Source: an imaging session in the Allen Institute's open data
# Inhibitory neurons in visual cortex favour faint, slow motion, and their response to a strong stimulus shifts over minutes

A simple account of cortical inhibition says that it grows with the input, keeping excitation in check. The inhibitory neurons in the upper visual cortex of this mouse mostly did otherwise. When contrasts were mixed, a faint grating drove them twice as strongly as a bold one. Most were also more active in front of an empty grey screen than during a stream of bold, mostly fast gratings.

More surprisingly, their answer to a strong stimulus was not fixed. The sustained response to a bold, slow grating faded almost to nothing over 14 minutes in which it was the boldest thing on the screen. Over the next 14 minutes, when it was the slowest thing on the screen, the response grew back and passed its starting size. The mouse ran almost without pause throughout, so this slow change can be seen apart from the large effect of locomotion. The fade did not recur later, however, and one session cannot separate the effect of the surrounding stimuli from that of elapsed time.

## The circuit and the experiment

Inhibitory neurons in primary visual cortex come in several families. Parvalbumin (PV) cells inhibit the cell bodies of excitatory neurons, and somatostatin (SST) cells inhibit their dendrites as well as other inhibitory cells. Vasoactive intestinal peptide (VIP) cells mainly inhibit SST cells, which inhibit them in return. More activity in inhibitory cells therefore need not mean more inhibition of excitatory ones.

In this five-month-old male mouse, the calcium indicator jGCaMP8s was targeted to all inhibitory families at once, so no cell's family is known. The account rests on 295 cells in seven planes, 82 to 296 µm deep, mostly in layer 2/3. An eighth, shallower plane held almost no signal. Cells at the image edges were set aside because brain movement made some of them appear to switch on at rest.

The session belongs to a learning study, but on this day there was no task. The mouse stood on a running disc and watched 1,092 gratings drift in eight directions, each for 2 s with 1 s of grey between. In a 14-minute contrast block, contrast varied from 5% to 80% at a drift rate of 1 Hz. In a 14-minute drift-rate block, contrast stayed at 80% and the rate varied from 1 to 15 Hz, or 25 to 375 degrees per second. Six minutes of grey followed, and then both blocks again. The mouse ran, at about 15 cm/s, for 95% of the first 37 minutes and 27% of the remainder.

The logged stimulus times were 20 s early and have been shifted accordingly. The contrast, rate and direction of each trial were inferred from numbered conditions and checked against the cells' responses. "Activity" is fluorescence above a cell's baseline, in percent (ΔF/F), and a "response" is its change from just before the grating. Numbers refer to running trials unless stated.

## 1. Among mixed contrasts, faint gratings drive the population harder than bold ones

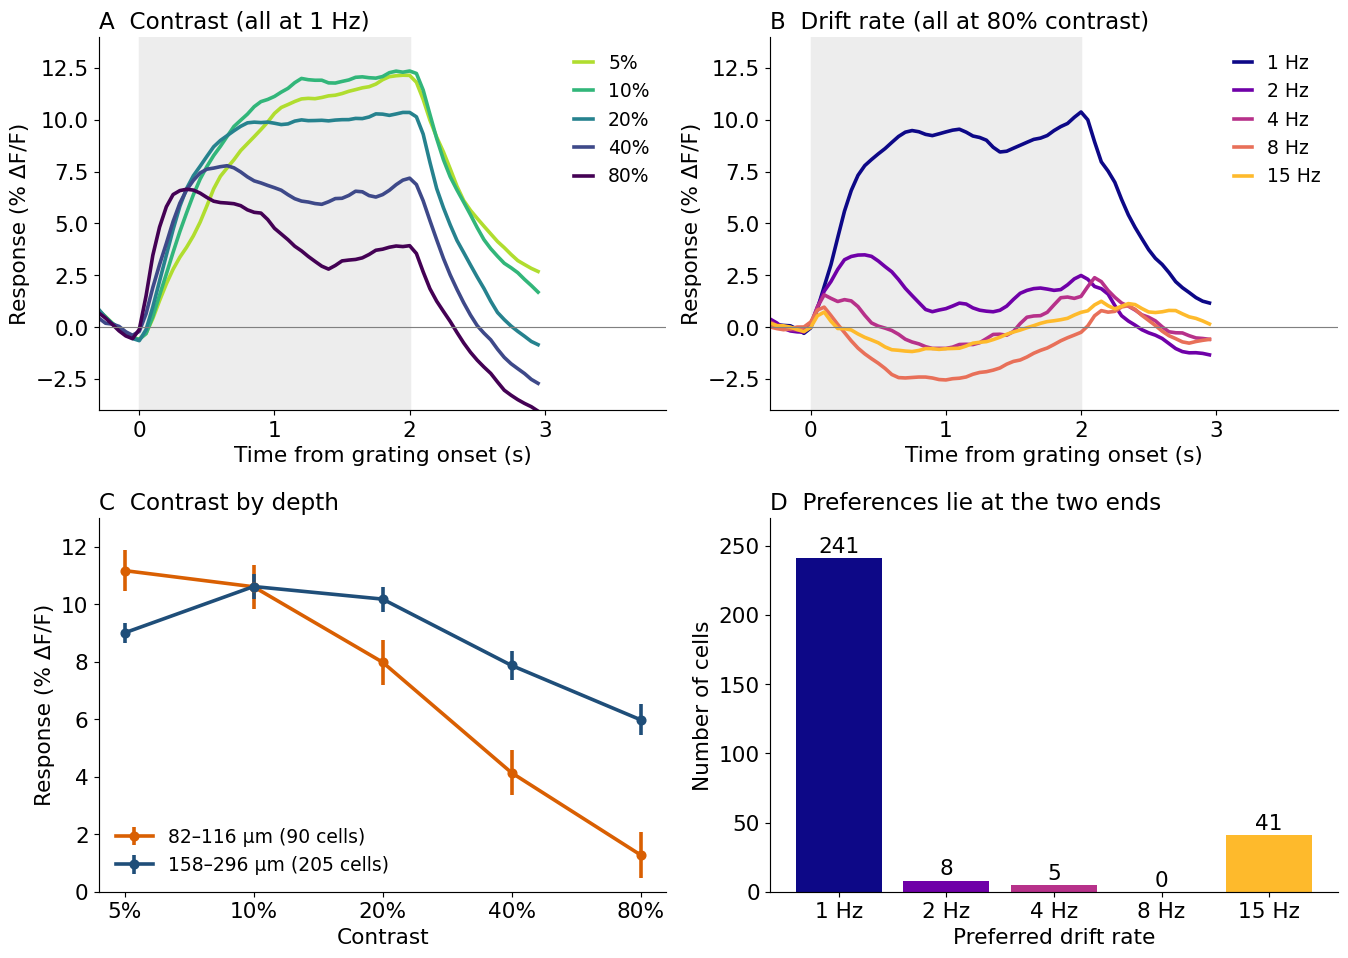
The average cell responded by 9.7% at 5% contrast, 10.6% at 10% contrast and only 4.5% at 80% (panel A). The faintest grating excited 267 of the 295 cells. Of the cells that reliably distinguished the two extremes, 143 preferred 5% and 63 preferred 80%. The inversion was steepest near the surface: cells at 82–116 µm fell from 11.2% to 1.3% across the contrast range, and deeper cells from 9.0% to 6.0% (panel C). These numbers belong to the contrast blocks. In the drift-rate blocks the same bold grating evoked 9.0% (panel B), a difference taken up in finding 2.

Bold gratings did act sooner. The population reached half its peak in about 0.1 s at 80% contrast and 0.5 s at 5%. But the response to the bold grating peaked at 0.35 s and then sagged, while the response to the faint one climbed until the grating ended.

Running speed was the same across contrasts, and the inversion survived full subtraction of the glow from surrounding tissue. It also held at each cell's best direction, so sharper tuning at high contrast cannot account for it. The faintest grating was as informative as the boldest, and intermediate contrasts were best. The population identified the direction of a single grating on 69% of held-out trials at both 5% and 80% contrast, and on 84–90% at the contrasts between, against a chance level of 12.5%.

Other work shows that VIP cells respond at low contrast and are suppressed at high contrast, while SST cells do the reverse (Millman et al. 2020, PMC7591255). The surprise here is how widespread the VIP-like pattern is. VIP cells make up about a fifth of layer 2/3 inhibitory neurons (PMC4460767), yet about half of these cells preferred the faintest grating to the boldest. Imaging may favour such cells. Alternatively, other families inherit the preference from layer 2/3 excitatory neurons, which also favoured low contrast in Millman's study. The timing suggests fast excitation followed by slower suppression that only strong stimuli recruit, plausibly through SST cells.

## 2. The response to a bold, slow grating fades and then regrows

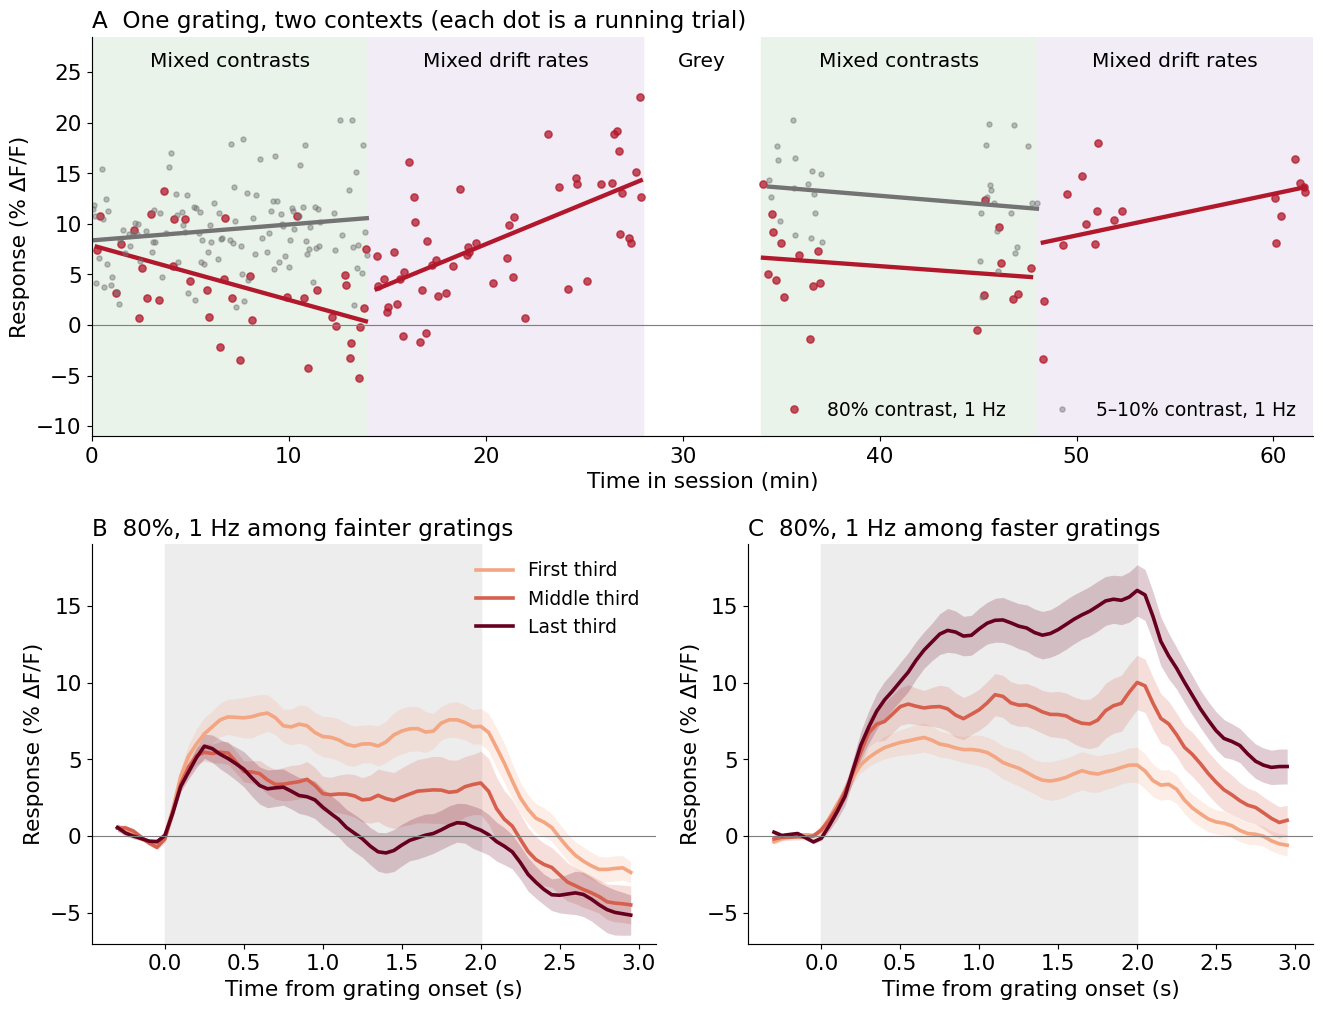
The preference for faint gratings was barely present at the start. In the first third of the opening block, the cells responded by 8.1% to the faintest grating and 7.0% to the boldest. The response to the boldest then fell to 3.3% in the middle third and 1.6% in the last. The response to 40% contrast faded too, from 8.5% to 2.0%, while responses to 5% and 10% contrast held steady (panel A).

The same 80%, 1 Hz grating also appeared in the next block, now among faster gratings of equal contrast. There its response rose through the three thirds from 5.0% to 8.3% to 13.1%. The response to 2 Hz grew by about 2 percentage points, and those to 4, 8 and 15 Hz stayed near or below zero. The fall and the rise at 1 Hz were both about five times their standard errors after allowing for direction, running speed and the preceding grating. They were widely shared: 233 cells trended down for bold gratings in the first block and up in the second.

The change lay mainly in the late part of the response (panels B and C). The first 0.4 s stayed between 4% and 6% throughout. The final second went from 6.7% to 0.2%, and then up to 14.2%. Bleaching or drifting focus would not spare faint gratings, spare the onset and then reverse. Nor is this carry-over from recent trials: a bold grating lowered activity during the next one by 2.9 percentage points, but had little effect on the one after.

The repeat blocks gave only partial support. In the second contrast block the response was low again but did not clearly decline further (6.3% to 5.2%). In the second drift-rate block it rose again (9.4% to 12.7%), on just 18 running trials. Fluorescence between gratings also drifted during the opening block, in a way that cannot be separated from bleaching, so the widening gap between faint and bold is firmer than any absolute fall in firing.

A guess at the mechanism is that the delayed suppression has an adjustable strength. Repeated exposure may first strengthen it. Across days, familiar gratings are known to recruit SST cells and disengage PV cells, with a delay after stimulus onset (Hayden et al. 2021, PMC8287992). Unbroken high contrast may then wear the suppression down, until a slow bold grating is treated like a faint one. A slow change in arousal or eye movements that affects only some stimuli remains possible.

## 3. A slow majority and a fast minority leave a gap between them

Drift-rate preferences lay at the two ends of the tested range, so the true optima may lie beyond it (first figure, panels B and D). Of the 295 cells, 241 responded best to 1 Hz and 41 to 15 Hz. Only 13 preferred 2 or 4 Hz, and none preferred 8 Hz. Merely doubling the rate from 1 to 2 Hz cut the average response from 9.0% to 1.8%. At 8 Hz, 123 cells were suppressed and 61 excited.

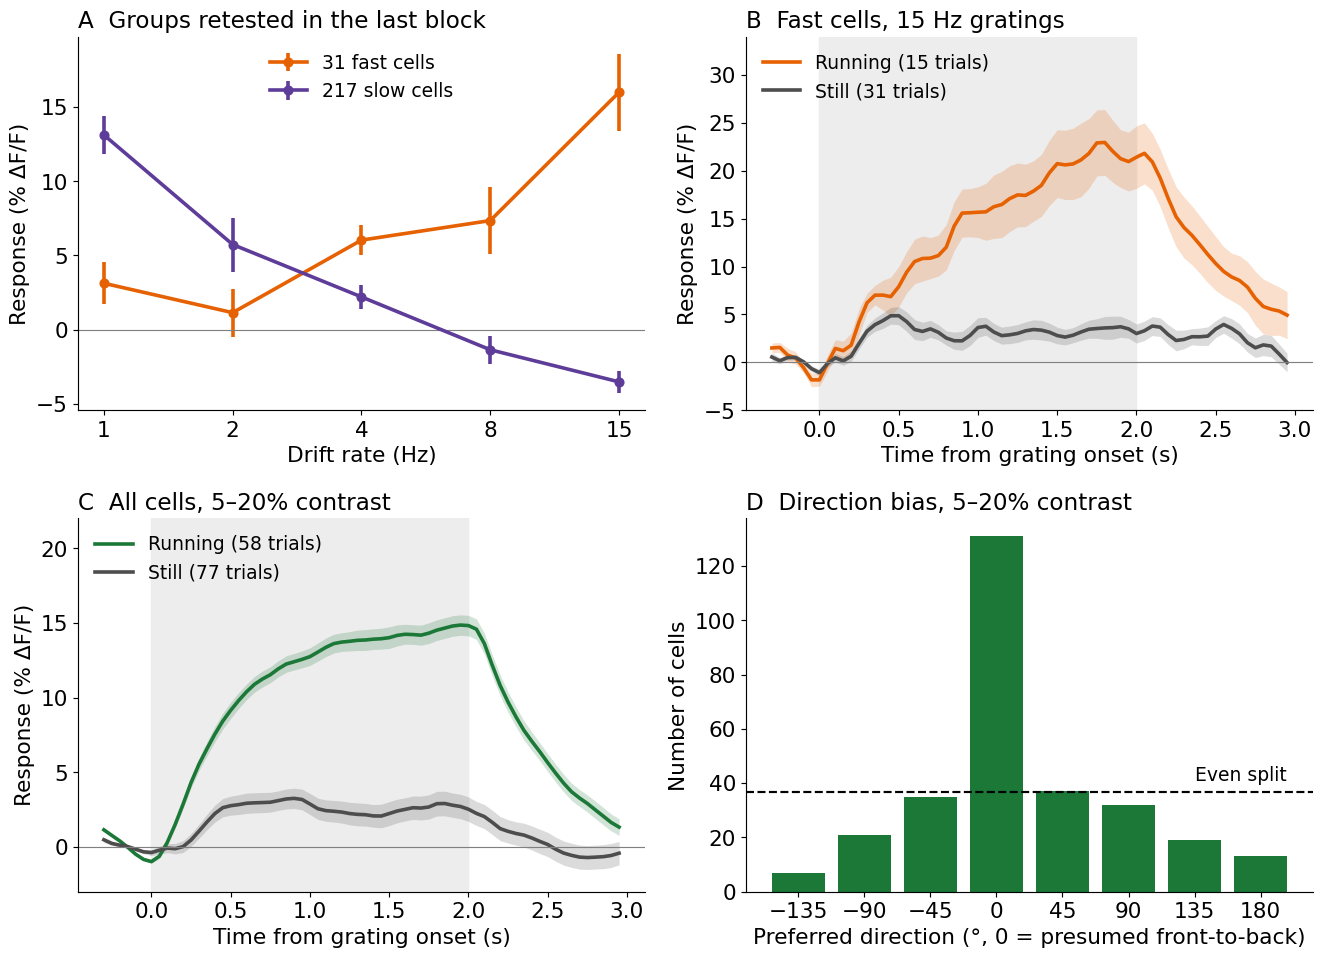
The division was lasting. In the first drift-rate block, 31 "fast" cells were reliably more active at 15 Hz than at 1 Hz, and 217 "slow" cells did the reverse. Half an hour later, 29 and 216 of them leaned the same way (panel A). Fast cells were rare near the surface, making up 3 of the 90 shallow cells and 28 of the 205 deeper ones. Their signal was their own, since the tissue around them hardly responded at 15 Hz.

Fast cells might be a subset of SST cells that suppress the slow majority. They rise under the stimuli that push the others down, and their calcium builds throughout the grating, as expected from the facilitating synapses that excite SST cells. Two observations argue for caution. Calcium can also accumulate during steady firing. And at 1 Hz these cells preferred 5% contrast to 80% (responses of 6.6% and 2.9%), which is not the usual SST pattern. They could instead be cells of several families that share a fast input pathway.

## 4. Running multiplies responses about fivefold

In the second half of the session, running and stillness alternated under the same stimuli. Running reliably raised the activity of 260 cells and lowered that of only 3. Gratings of 5–20% contrast evoked 12.5% during running and 2.6% during stillness (panel C above).

Fast cells depended on running just as much. Their response to 15 Hz was 16.0% in the running mouse and 3.3% in the still one (panel B above). The two responses began similarly, but only during running did the signal go on growing, to 21.5% in the last half-second.

Four-fifths of the still trials came from two rests of seven to eight minutes, but prolonged drowsiness is not the whole explanation. Even in pauses of 45 s or less, responses to the most effective gratings dropped to 3.7%, against 11.2% on neighbouring running trials. Locomotion and the arousal that accompanies it cannot be separated here.

Running is known to raise visual activity in PV, SST and VIP cells alike (Pakan et al. 2016, PMC5030095). It also makes cortical responses more sustained (Horrocks et al. 2024, PMC11289260) and boosts thalamic responses to high temporal frequencies (Aydın et al. 2018, PMC6242985). Stronger thalamic drive together with neuromodulation is therefore a likely cause. Recordings made only at rest would have missed most of what the fast cells do.

## 5. Direction preferences are biased and stable

At 5–20% contrast, 131 cells (44%) responded best to one and the same direction, where an even split would give 37 (panel D above). That direction evoked 14.5% on average and its opposite 9.7%. Ninety-three cells reliably preferred it to its opposite, and only 2 did the reverse. At 40–80% contrast in the same blocks, the asymmetry largely vanished (8.9% against 7.8%). It was not confined to faint gratings, though: in the drift-rate blocks the bold 1 Hz grating showed it too (14.8% against 9.4%, on 18 trials).

If the conditions follow the usual convention, this direction is front-to-back, the way the world moves past a running mouse. Millman and colleagues found that same low-contrast bias in VIP cells and, more weakly, in layer 2/3 excitatory cells. Here it marks a large part of the inhibitory population, perhaps because these cells pool input from similarly biased excitatory neighbours.

Direction tuning held while response size changed. Among 266 tuned cells, tuning curves from the two contrast blocks, 34 minutes apart, had a median correlation of 0.81. Trials divided without regard to time gave 0.80, and curves from different cells gave 0.11. For the bold, slow grating alone, curves from its weak and strong periods matched as well as random halves of the same few trials (0.50 and 0.47). The slow change of finding 2 thus seems to alter how strongly cells respond while leaving their direction preferences largely in place.

## 6. An empty screen releases most cells from bold, fast gratings

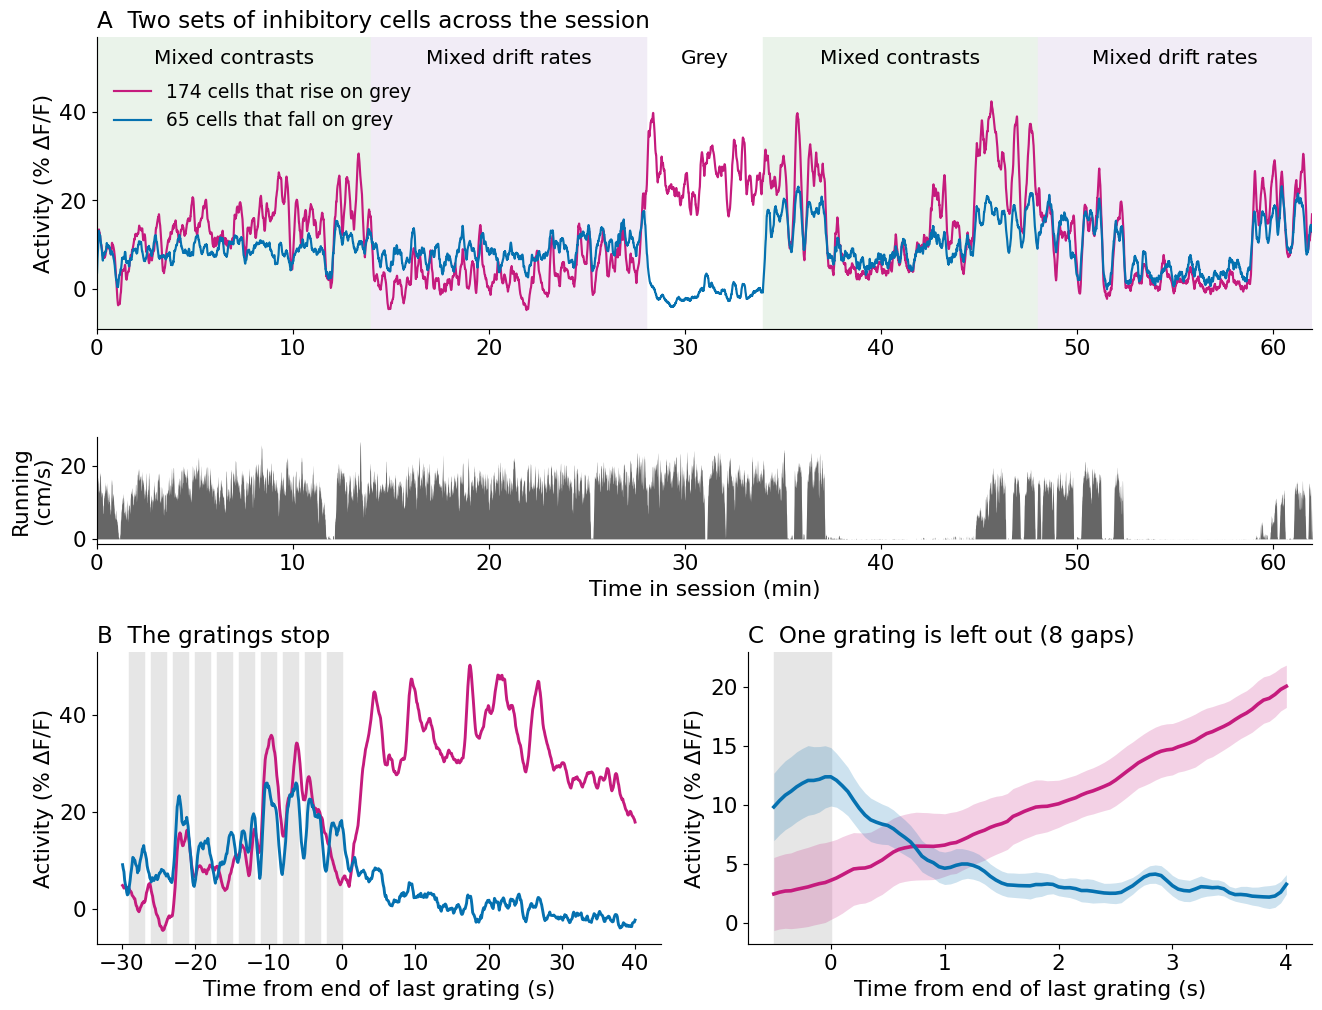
When the first drift-rate block gave way to six minutes of grey, the population split (panels A and B). Activity rose in 174 cells, from an average of 6.7% to 25.7%, and fell in 65, from 10.5% to about zero. Running speed hardly changed (16 and 17 cm/s). The rise began about 1.5 s after the last grating, reached a first peak near 4.5 s and partly subsided, but activity stayed high for the whole six minutes.

Grey was not the best stimulus, however. When slow gratings of mixed contrast returned, at the same running speed, the cells that had risen stayed just as active (28%) and those that had fallen climbed to 18%. The whole population averaged 16% on grey and 25% over the next three minutes of gratings.

The long grey period happened only once, but occasional missing gratings gave a further test. In the drift-rate blocks, the same 174 cells climbed from 3.5% to 20% across such 4 s gaps, rising in seven of eight (panel C). In four gaps in the contrast blocks, they started high and showed no net climb. A sharp response to the end of a grating was rare: under any one contrast or rate, at most 13 cells showed one.

The two sets also treated contrast differently. Both responded by about 9% to the faintest grating. At 80% contrast in the same blocks, the cells that rose on grey managed only 1.3%, whereas those that fell on grey reached 11.6%. Fast cells were found in both sets, so this is not the same division as the one by drift rate.

The simplest reading is that most of these cells are tonically active in a running mouse, and that bold, fast gratings hold them down for seconds after they end. The usual one-second pause is then no true resting state. The cells that rise on grey behave like VIP cells and those that fall like SST or PV cells, although these are resemblances only.

## 7. Cells fluctuate together, with or without a stimulus

With the effects of stimulus and running speed set aside, the activity levels of pairs of cells still varied together from trial to trial. Their mean correlation was 0.20, against zero for time-shifted records, and 0.14 after full subtraction of the surrounding glow. One shared fluctuation carried a quarter of this variability. Distance mattered little: the correlation was 0.21 for cells less than 50 µm apart and 0.18 beyond 300 µm.

Cells kept their partners when the gratings stopped. The pattern of pairwise correlations on the grey screen matched the pattern during gratings with a correlation of 0.67. Cells with similar visual tuning also tended to fluctuate together on the empty screen (0.39). Stillness altered the pattern more than removing the stimulus did, lowering the match to 0.36. That difference lay in slow swings of activity, since for changes within a single trial the two matches were alike (0.54 and 0.53).

The cells that rose on grey formed the tighter group, with correlations of 0.26 among themselves, compared with 0.12 among those that fell. Yet the two sets were positively correlated with each other (0.15), which counts against a simple seesaw of mutual inhibition. A widespread common input, such as arousal or local excitatory activity, probably outweighs any rivalry between them.

## What this session adds

In this one mouse, upper-layer inhibitory neurons were most engaged when the animal ran and the scene was faint and slow. Bold, fast gratings held most of them below their level on an empty screen, while a smaller, deeper group preferred very fast motion. Drift-rate and direction preferences lasted, while the sustained response to a strong stimulus changed severalfold within a quarter of an hour. Whether that change is made by SST cells, and whether excitatory neurons end up more or less inhibited, would require identified cell types and a recording of their targets.

